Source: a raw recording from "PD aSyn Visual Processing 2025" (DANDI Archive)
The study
The authors study visual processing in mice in relation to alpha-synuclein, the protein that aggregates in Parkinson's disease, using two-photon imaging of primary visual cortex (V1).

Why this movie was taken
It is one of many recordings in the collection, not chosen for what it shows, and may be uneventful. Neurons carry jRGECO1a, a red calcium indicator that brightens when they fire. Left panel: fluorescence, fixed contrast. Right panel: change from baseline (dF/F against each pixel's 25th percentile in this clip), black -7.7% to white +34.0%; its fine grain is noise, and tissue movement can make small bright specks flicker. The file is labelled both 'spont' (spontaneous) and 'DG' (probably drifting gratings), under two mice (22 and 308), so stimulus, animal and time point are uncertain. The mouse is male; disease model or control is not stated, and no stimulus times are stored. Imaged at 10 Hz; 4 raw frames averaged per movie frame, so 150 frames cover 0 to 59.6 s, an excerpt (raw frames 354-953 of 1500). Rigid motion correction and smoothing were applied; bleaching was not corrected. Scale not recorded; the view may be rotated or mirrored.

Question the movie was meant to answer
Does fluorescence in this field of V1 change during the clip, and if so where, when and how strongly?

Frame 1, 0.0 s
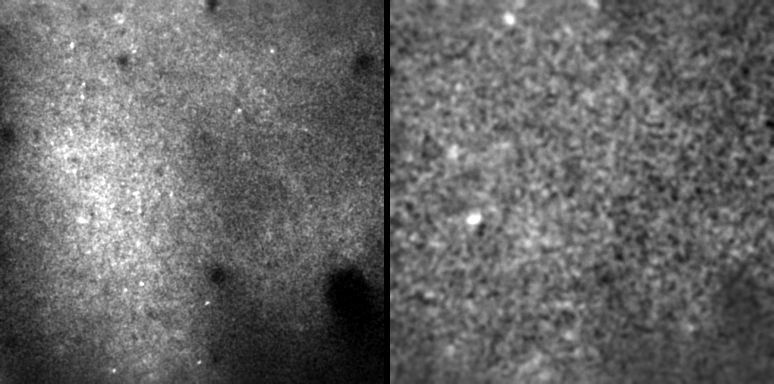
This is a patch of mouse V1, where excitatory and inhibitory neurons are embedded in neuropil, a felt of axons, dendrites and synapses. When a neuron fires, calcium enters through voltage-gated channels and binds jRGECO1a, which brightens quickly and, in mouse V1, loses half its signal in about 0.4 s [PMC4846379], so in these 0.4 s averages a burst should appear as a brief rise in a cell body or process. The recording asks which elements become active, and whether they do so singly or together; alpha-synuclein is concentrated in presynaptic terminals, so its accumulation could alter that activity, although this animal's disease status is unknown.

At the outset the neuropil is already raised, about 9% above its baseline for this clip, so shared activity is probably under way. Its fluorescence is strongest in a broad band that probably reflects uneven expression or optical access rather than firing. The round dark gaps are probably blood vessels, which lack indicator. Small bright puncta may be processes or the lysosomal indicator deposits described for jRGECO1a in mouse V1 [PMC4846379]. Two compact sites stand clearly above this raised background, one within the bright neuropil and one at a small ring-like profile, probably a soma, near the field's edge; a third is weaker. They are probably active neurons, but one frame cannot exclude tissue movement.

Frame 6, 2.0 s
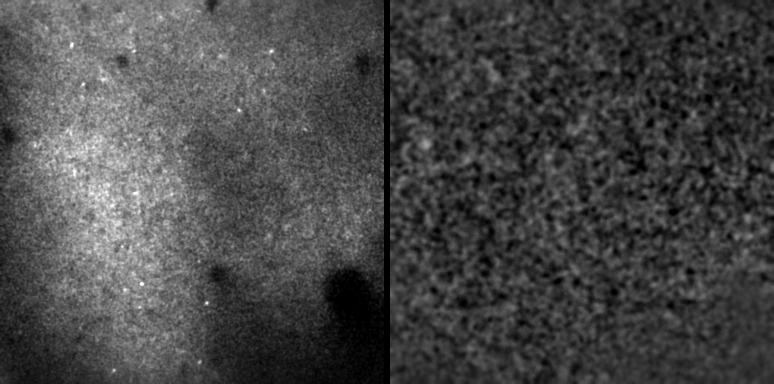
The neuropil across this patch falls back to baseline together, while the few compact sites fade over about a second and at separate times. Tissue-wide signal dips slightly at 0.4 s, peaks at 0.8 s near 10% above baseline, then returns to baseline by 2.0 s. Bleaching would not recover as it does at 0.8 s, so this probably reflects shared synaptic and axonal activity rising and subsiding; in other V1 recordings neuropil fluctuates coherently over at least 200 micrometres and depends on brain state [PMC5519560]. A change of focus could also dim everything at once, but the persistent puncta keep their contrast throughout, which favours a real fall.

The site within the bright neuropil weakens from about 35% to 20-25% above baseline between 0.0 and 0.8 s and is gone by 1.6 s, consistent with a burst ending. The ring-like profile near the edge weakens, brightens again at 1.2 s and is gone by 2.0 s, while a curved profile in the upper field lights up mainly at 0.8 s. Their different timing suggests sparse firing that is not locked together, and the multi-frame courses of the first two suit neurons better than movement.

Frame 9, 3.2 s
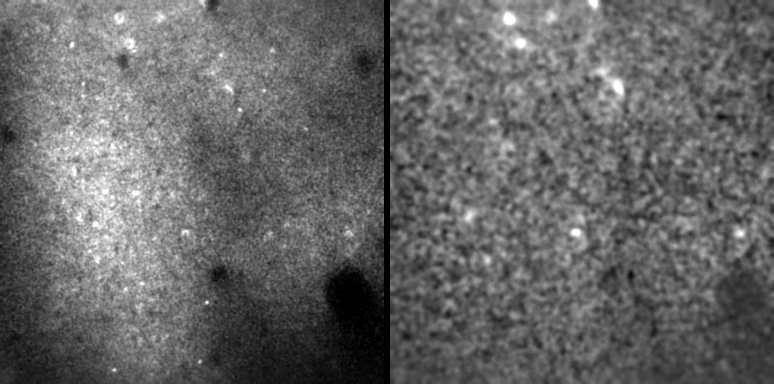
At least half a dozen neurons brighten almost together by 3.2 s, the clearest sign so far of grouped rather than independent activity. Several, near the upper edge and in mid-field, show bright rings or arcs around darker centres, as expected for somata whose jRGECO1a is mostly kept out of the nucleus. They are scattered and quiet at 2.8 s, so common input or a brief network event probably recruited them; their order is unresolved within 0.4 s.

The neuropil rises with them, but not steadily: it partly recovers at 2.4 s, dims again on one side at 2.8 s while a few different compact sites glow opposite, then brightens everywhere, to about 9% above baseline. Shared synaptic input could do this. The persistent puncta neither fade nor sharpen measurably as the somata appear, so a change of focus is an unlikely main cause. A visual trigger cannot be tested without stimulus times.

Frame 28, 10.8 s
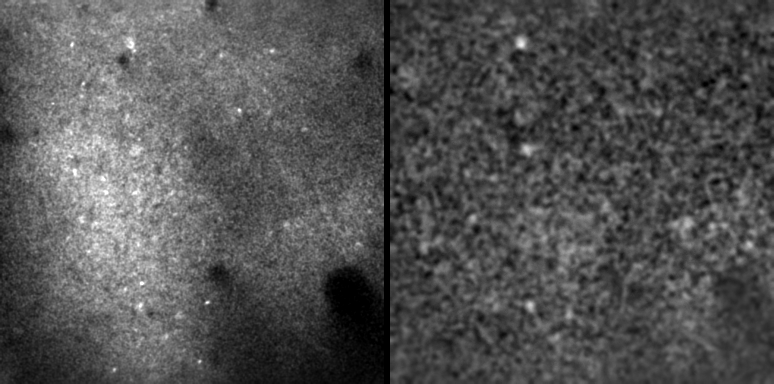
The grouped event ends quickly, and a second, broader one follows at 6.0 s. Nearly all the neurons active at 3.2 s are near baseline by 4.0 s, as expected for jRGECO1a after a short burst, although the curved upper-field profile is still lit at 3.6 s. At 6.0 s more than a dozen compact sites, probably neurons, brighten from the upper edge to the lower field while neuropil stands about 9% above baseline; by 6.4 s the neuropil has dropped and only a few upper-field sites remain. Several recruits were absent at 3.2 s, so successive groups differ, although the soma beside the small upper vessel takes part in both.

Activity then thins. The curved profile fires again at intervals from 7.2 to 9.6 s, and a site at the upper edge recurs at 9.6-10.0 s. A ring-shaped soma near the lateral edge gives the strongest response, about 40% at 8.4 s and nearly 60% at 9.6 s, fading through 10.0 and 10.4 s. Two peaks separated by partial decay suit two bursts rather than a movement flash.

Neuropil fluctuates throughout, falling almost to baseline at 4.0 and 8.0 s and declining again by 10.8 s. The soma beside the small vessel stays bright from 9.6 to 10.8 s during that decline, so local firing is not simply following the shared signal.

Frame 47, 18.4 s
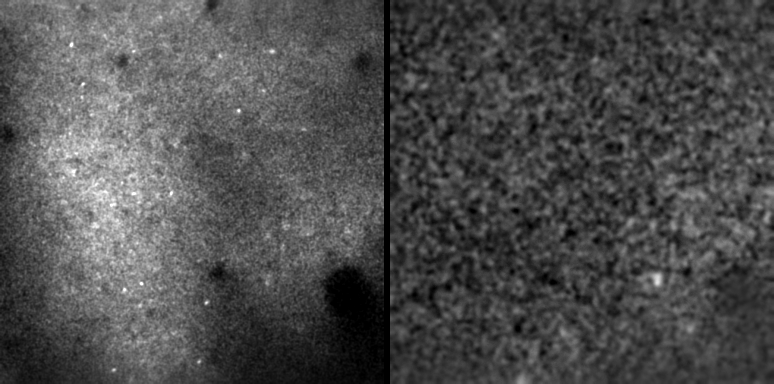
Neurons across the patch fire in two grouped events, at 12.4-12.8 s and at 14.4 s, each arising out of a tissue-wide quiet phase. Neuropil sinks to the lowest level so far at 12.0 s, then leaps by about 11% within 0.4 s and stays high through 12.8 s. Mainly upper-field cells respond, including the curved profile at 12.4 s and a cell near the upper edge in both frames. By 13.2 s the signal has collapsed again, and just one weak site stands out.

After a second dip at 13.6 s, more than a dozen soma-sized sites brighten at 14.4 s with the neuropil, and most are near baseline by 14.8 s. Their membership differs from the preceding group's. The soma beside the small vessel, active at 10.8 s, takes part again, so the same cell can fire both with and outside a group. Such alternation could reflect swings in cortical state or repeated shared input such as a stimulus. The persistent puncta are about a tenth weaker at 14.0-14.4 s than at 13.2 s, so slight movement may contribute to the second event.

Neuropil then stays low, apart from a rise at 17.6 s with few active cells. By 18.4 s one compact site near the large vessel, probably a neuron, dominates.

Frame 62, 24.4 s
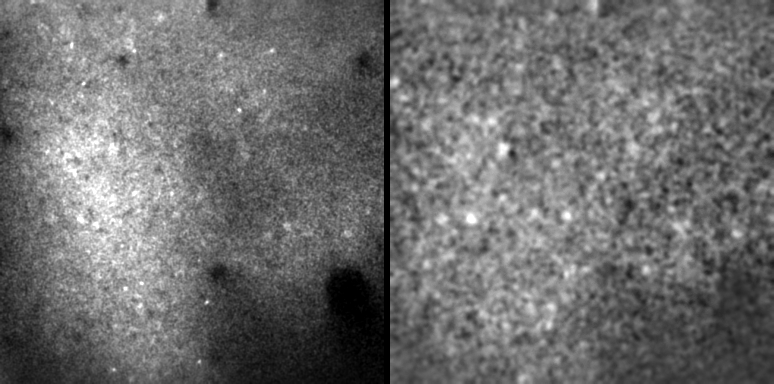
Neurons in this patch first fire sparsely, then many brighten together from 24.0 s as the neuropil rises, another grouped event. Before it, one compact site replaces another at 19.2 s. The soma beside the small upper vessel builds from 22.0 s, reaches nearly 40% above baseline at 22.4 s and decays through 22.8 s, joined at its peak by a site at the upper edge. That course suits a burst followed by calcium clearance.

Shared signal and cell firing separate again: neuropil rises broadly at 21.6 s with only faint sites, perhaps input that drives few of these cells to fire, and the vessel-side soma outlasts the deep dip at 22.8 s. One site in the bright band brightens from 23.2 s, while neuropil is still low, and is among the active cells at 24.0 s; it may have led the event. It coincides with a persistent punctum, so movement is not fully excluded.

At 24.0 s at least ten sites are lit, and by 24.4 s the shared signal is highest in the bright band. Persistent puncta keep their contrast as the event grows, favouring real activity, although one bright-band site at 24.4 s has a dark partner, as local displacement can produce.

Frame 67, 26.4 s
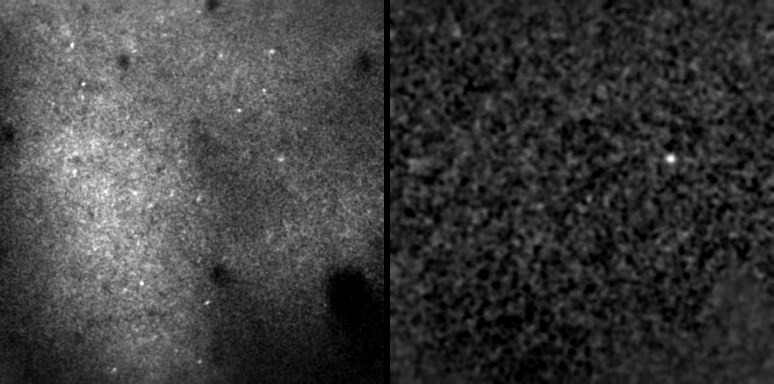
The grouped event moves to a new set of cells at 24.8 s, when at least seven compact sites, probably neurons, brighten together, mostly in the upper field with two nearer the large vessel. Almost none were lit at 24.4 s, so the event recruits neurons in succession. Most fade by 25.2 s, but one mid-field site and one beside the large vessel linger, and an upper-field member is bright again at 25.6-26.0 s.

A further neuron then gives the most convincing single-cell transient so far: a mid-field soma rises from near baseline to about 40% at 25.6 s, peaks near 65% at 26.0 s, when several other cells are also active, and falls below half of that by 26.4 s. That course at a fixed position matches a burst followed by jRGECO1a's half-decay of about 0.4 s in V1 [PMC4846379], and not a one-frame movement flash.

The neuropil stays raised through 26.0 s, then drops below baseline at 26.4 s. Persistent puncta do not change contrast at that step, so shared activity probably subsided. They do weaken sharply at 25.2 s, so movement may blur that frame.

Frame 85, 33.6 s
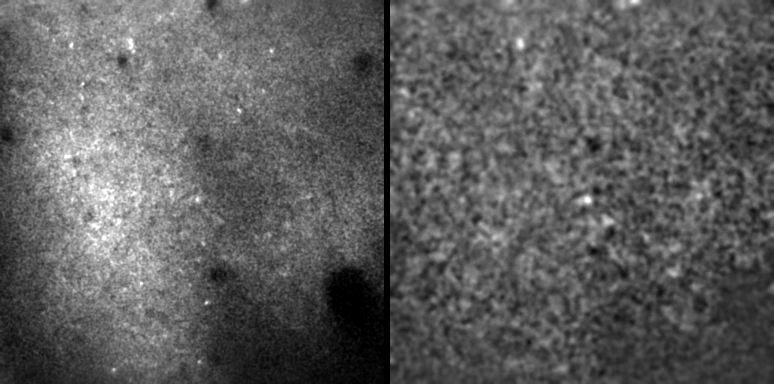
The patch passes through a deep quiet phase and then recruits neurons in changing groups, repeating the earlier quiet-then-active sequence. Through 27.2-27.6 s the neuropil is low almost everywhere and no cell stands out. It has partly recovered by 28.8 s, with one compact site active. By 30.0 s that site is silent and four others form a loose oblique chain, perhaps neighbouring neurons sharing input or parts of one process.

Neuropil dips again at 30.4 s, and a broader event follows at 31.2 s, when two probable somata near the large vessel give strong responses while several weaker sites brighten across the patch. One of those somata follows a clear single-cell course: about 20% at 30.8 s, 44% at 31.2 s, then 27% and 12%, as expected for a burst and calcium clearance. The other members fade sooner, so most bursts were short.

After another dip at 32.0 s the neuropil recovers, and by 33.6 s sites at the upper edge and beside the small upper vessel are active. The mid-field site from 31.2 s also returns at its earlier strength. It coincides with a faint persistent punctum and has dark patches nearby, so renewed firing and slight displacement cannot be separated here.

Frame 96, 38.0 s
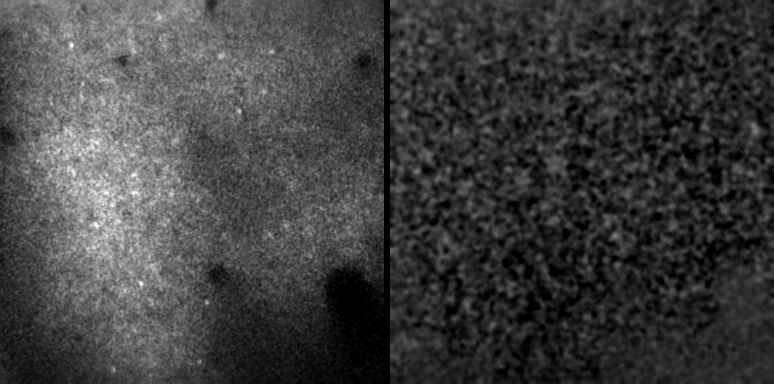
Neurons across the patch fire together from 34.0 to 34.4 s, one of the broadest grouped events so far, and a different group follows two seconds later. At 34.0 s at least a dozen compact sites brighten above raised neuropil, led by cells in the bright band and upper field; at 34.4 s some persist while others, including another bright-band soma and a ring-shaped profile lower down, strengthen. Several look soma-like in raw fluorescence, favouring real calcium entry.

Both neuropil and most cells collapse at 34.8 s. The bright-band soma then fires again: from about 40% at 34.4 s it falls to 9% and returns to 37% at 35.2 s as neuropil rebounds, so this is a second burst rather than a long one. By 36.0 s it too is quiet and neuropil is back near baseline.

At 36.4 s neuropil jumps and mainly upper-field and mid-field cells respond. One near the upper edge stays bright through 37.2 s, outlasting the neuropil. Shared input may thus engage different subsets on successive swings.

By 37.6 s the patch is quiet while persistent puncta remain sharp, so the fall is probably real; the puncta fade only at 38.0 s, when movement or focus has changed.

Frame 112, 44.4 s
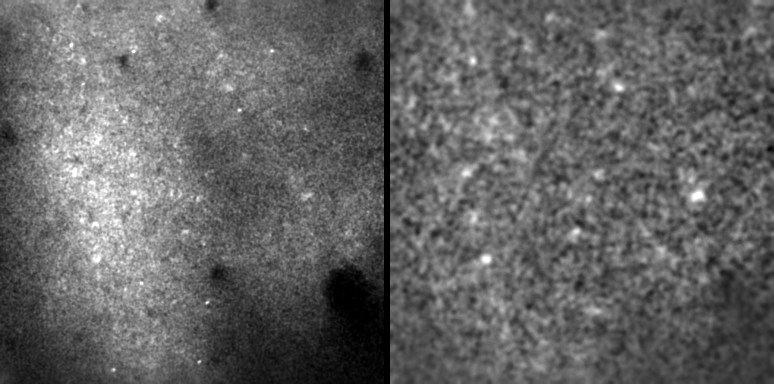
The patch leaves its quiet phase with a staggered run of firing, then alternates between quiet and active before firing as a group by 44.4 s. Neuropil has recovered by 38.8 s, and at 39.2 s several upper-field cells and one cell above the large vessel are bright. At 40.0 s that cell is still lit, but most of its companions are new, including sites at the lateral edge and beside the large vessel. By 41.2 s two cells near the upper edge dominate. Such turnover suits sparse firing under changing input. Persistent puncta are about a sixth weaker at 38.8-39.6 s, so movement may affect the first part of this run.

Neuropil falls at 42.0 s. At 42.4 s the one clear site lies close to a persistent punctum, so movement may explain it, but at 42.8 s the cell above the large vessel fires briefly, reaching about 30%, with two cells toward the edge nearby. Neuropil bottoms out again at 43.2 s, and a few cells fire against it at 43.6 s.

By 44.4 s at least six compact sites stand out. The cell above the large vessel is the strongest and soma-like in raw fluorescence, so its return probably reflects renewed firing. A diffuse patch in the bright band, seen at 40.0 s, also returns, perhaps local dendrites or terminals. Puncta keep their contrast at 44.4 s, which favours real shared activity.

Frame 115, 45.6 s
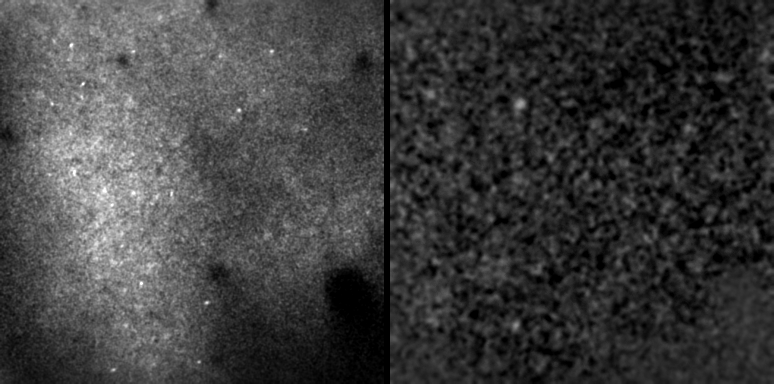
The patch leaves its grouped event one cell at a time, with individual neurons still firing as the shared signal collapses. By 44.8 s nearly all the 44.4 s sites have faded, including the cell above the large vessel, while neuropil stays high and other sites appear more weakly, including a cluster in the bright band. One upper-edge cell spans the event: present at 44.4 s, clearest at 44.8 s and fading at 45.2 s. That time course at a fixed position suits a burst followed by calcium clearance.

At 45.2 s neuropil falls and a compact soma beside the bright band gives the strongest response, visible in raw fluorescence but gone by 45.6 s. As neuropil drops further, a fainter upper-field site is present at 45.2 and 45.6 s, so local activity again departs from the shared signal.

The dip below baseline probably reflects waning shared input. Persistent puncta show no clear change in contrast as it deepens, so a focal shift is not needed to explain it.

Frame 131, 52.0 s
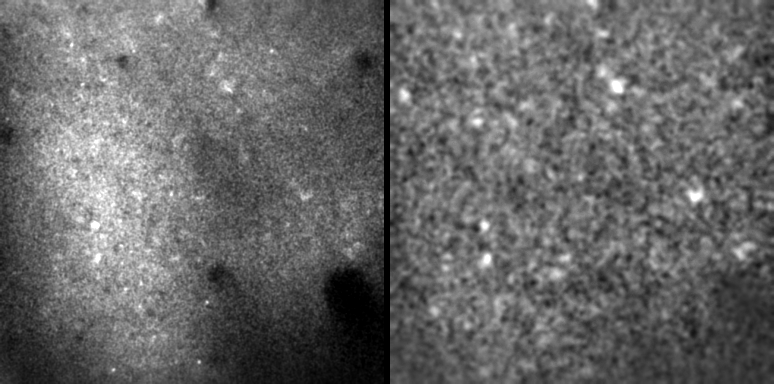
The patch alternates between brief firing and quiet for six seconds, then fires as a broad group at 52.0 s. The cell above the large vessel is active again at 46.0-46.4 s, as neuropil briefly recovers, and only then does the patch fall quiet, with no clear active cell at 47.6 s. From 48.4 to 49.6 s a cell near the upper edge stays about 30% above baseline, the longest response so far, with a weaker one below it at 48.8 s. It is a compact, filled spot, bright even in raw fluorescence, perhaps a small soma or one cut above its nucleus. At 49.6 s neuropil rises and several other cells join, including a mid-field soma.

Nearly all are silent by 50.0 s as neuropil collapses. Two cells, one in the bright band and one in mid-field, fire against this low background at 50.4 s. The cell above the large vessel appears faintly at 50.8 s, reaches about 36% at 51.2 s, nearly fades at 51.6 s and is among the strongest of the many probable neurons lit at 52.0 s, including an upper-field pair and two in the bright band. It therefore fired before the group.

Puncta contrast does not change clearly at 52.0 s, and several sites look soma-like in raw fluorescence, supporting real firing.

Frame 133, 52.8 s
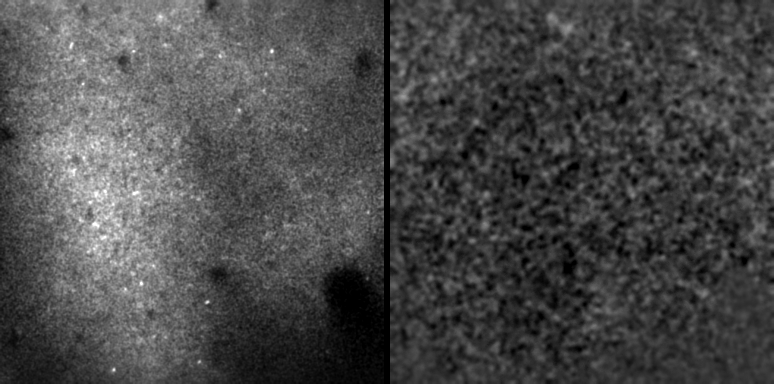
The grouped event ends within 0.8 s, with neurons switching off at different rates as the shared signal collapses. At 52.4 s the cell above the large vessel, the upper of the two bright-band cells and the brighter member of the upper-field pair are still lit but weaker, as are sites at the lateral edge and in the upper bright band. The lower bright-band cell and the site beside the large vessel are already near baseline. The survivors fade in place, the cell above the large vessel from about 37% to 23% to 5%, which suits calcium clearing after bursts that were probably longer or later. By 52.8 s all are quiet, leaving only a faint patch at the upper edge.

Neuropil falls first from mid-field toward the large vessel, then almost everywhere. Waning synaptic input could silence cells and neuropil together, repeating the earlier active-then-quiet swings. Persistent puncta keep the same contrast from 52.0 to 52.8 s within their scatter, so a returning focal plane is not needed to explain the drop.

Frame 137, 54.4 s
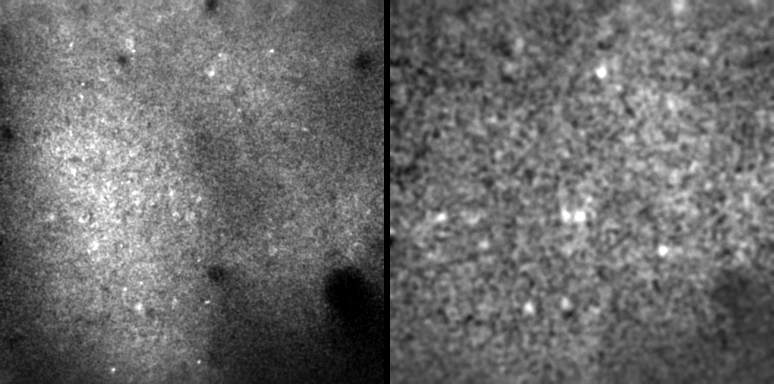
The patch stays quiet for more than a second, then fires as a group within one 0.4 s step. From 52.8 to 54.0 s no neuron stands out. Neuropil partly recovers on the bright-band side at 53.6 s while the opposite side stays low, then sinks nearly everywhere by 54.0 s, so the quiet phase is not perfectly uniform.

At 54.4 s at least six compact sites, probably neurons, light together: one in the upper field, a close mid-field pair, one on the mid-field side of the large vessel, one in the bright band and two in the lower field. Neuropil jumps with them by nearly 12%, most from mid-field to the large-vessel side. Such an abrupt start suits shared input reaching many cells at once, though firing order within the step is unresolved. The cell above the large vessel, strong in the preceding event, is not among the leaders, so membership changes again.

Several sites look soma-like in raw fluorescence, supporting calcium entry. Persistent puncta do not change contrast measurably across the step, so a focal shift is unlikely to have produced the synchrony.

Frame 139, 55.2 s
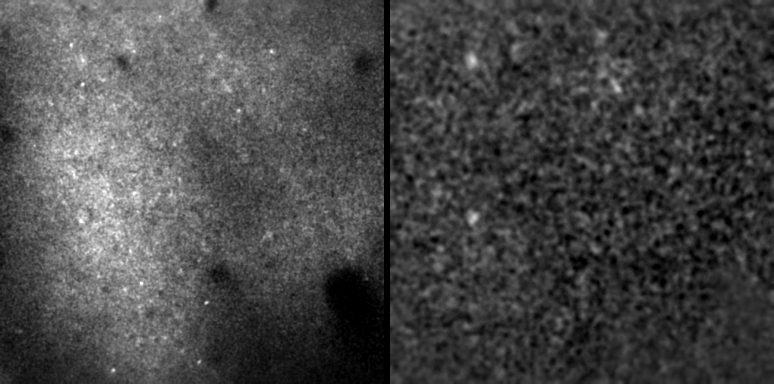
The grouped event breaks up within 0.8 s as shared activity subsides, while a few other neurons fire late. By 54.8 s the mid-field pair, the upper-field cell and the lower-field sites are near baseline, so their bursts were brief. The cell on the mid-field side of the large vessel fades more slowly, from about 38% to 25%, and a faint ring now extends below its bright spot, which supports a soma clearing calcium; it is silent by 55.2 s. A site beside the large vessel appears only at 54.8 s.

A bright-band site builds from a trace at 54.8 s to among the clearest responses at 55.2 s, joined by one in the upper field and a weaker, elongated profile, perhaps a process. The bright-band site's rise against falling neuropil suggests local firing outside the shared signal.

Neuropil drops in two steps, ending lowest from mid-field toward the large vessel. Waning synaptic input could explain this. Persistent puncta weaken slightly at 54.8 s and recover at 55.2 s, so a small movement may shape the second step.

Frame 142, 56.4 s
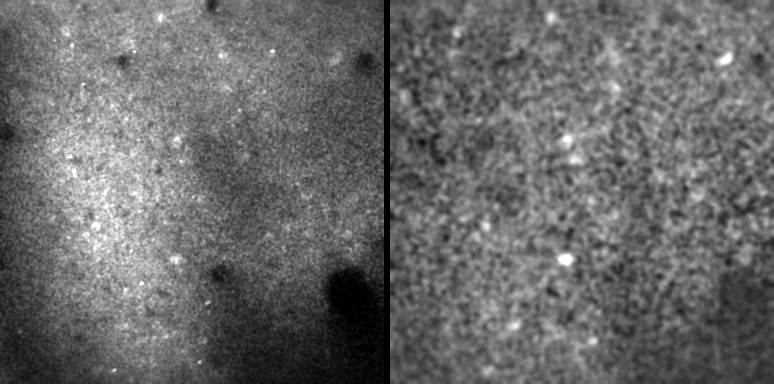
Neurons in this patch pass through the deepest quiet phase so far, then rebuild into another grouped event in two visible steps. At 55.6 s neuropil is about 6% below baseline almost everywhere, and the late-firing cells have gone silent. By 56.0 s neuropil partly recovers, mainly in the lower field. An upper-field cell fires, while weaker sites appear beside the small vessel at the band's edge and lower down.

At 56.4 s neuropil jumps across the patch and at least seven compact sites, probably neurons, are lit, including a close mid-field pair and a cell near the upper-lateral vessel. The site beside the small vessel has grown from about 27% to 48%, the strongest response here, and looks soma-like in raw fluorescence, whereas the upper-field cell no longer stands out above its surroundings. This staggered start suits rising shared input that recruits cells at different times.

Persistent puncta keep the same contrast across both steps, favouring real calcium entry over a change of focus.

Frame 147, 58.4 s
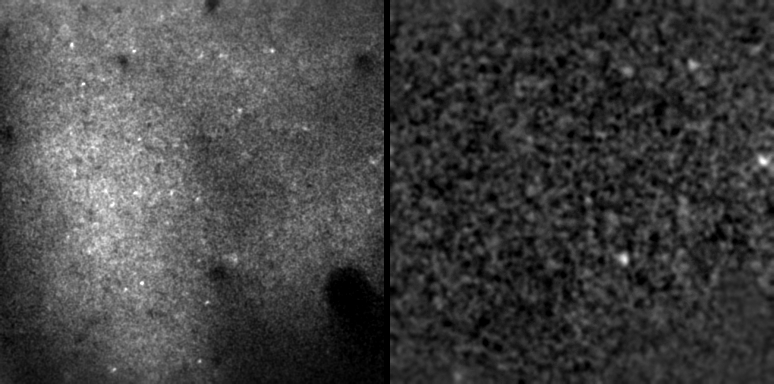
The grouped event turns over at 56.8 s, when at least eight compact sites, probably neurons, are lit, then subsides cell by cell before a second group fires at 58.0 s. The strong cell beside the small vessel has halved by 56.8 s, while three upper-field cells and one beside the large vessel strengthen, so recruitment is again staggered. This set is familiar: about eight of its positions were also lit together at 24.8 s, far more than chance overlap, so the same ensemble seems to have been recruited twice.

One upper-edge cell builds from 56.4 s, stays near 40% through 57.2 s and fades at 57.6 s, as expected when calcium clears after prolonged or repeated firing. Its ring-shaped neighbour fades too, then brightens again at 58.0 s as neuropil rebounds.

That rebound engages mostly different sites, at least as many as at 56.8 s, led by one at the lateral edge and another on the opposite side of the small vessel. Both outlast the neuropil collapse at 58.4 s, decaying by less than half, which suits lingering calcium in individual cells. Waning shared input probably drives the collapse, but persistent puncta are blurred at 57.6-58.0 s and sharpen at 58.4 s, so movement may inflate this second group and deepen its end.

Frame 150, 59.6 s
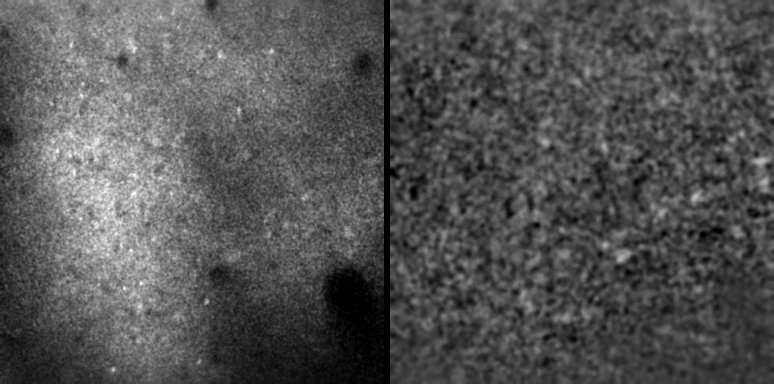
The patch briefly goes quiet, fires sparsely, then regains shared signal without another strong grouped event. By 58.8 s the lateral-edge cell and the one beside the small vessel are near baseline, so their outlasting of the neuropil was probably brief calcium clearance. At 59.2 s a bright-band cell gives the only strong response, also visible in raw fluorescence, and is silent by 59.6 s, as a short burst would be.

Neuropil rises in part at 59.2 s and more broadly by 59.6 s, when only weak sites stand out, mostly toward the large-vessel side. Faint signal returns at the small-vessel and lateral-edge positions, perhaps renewed weak firing, but dark streaks nearby and fading puncta make tissue displacement a strong rival.

Over the clip, this V1 patch thus shows repeated brief firing in changing, partly recurring subsets of cells atop shared swings. Patterns of active sites resemble one another most at separations that are multiples of 4.0 s, the interval at which neuropil rises in two other recordings labelled as gratings, so gratings may have been shown here; without stimulus times this stays an inference, and no disease link can be tested.

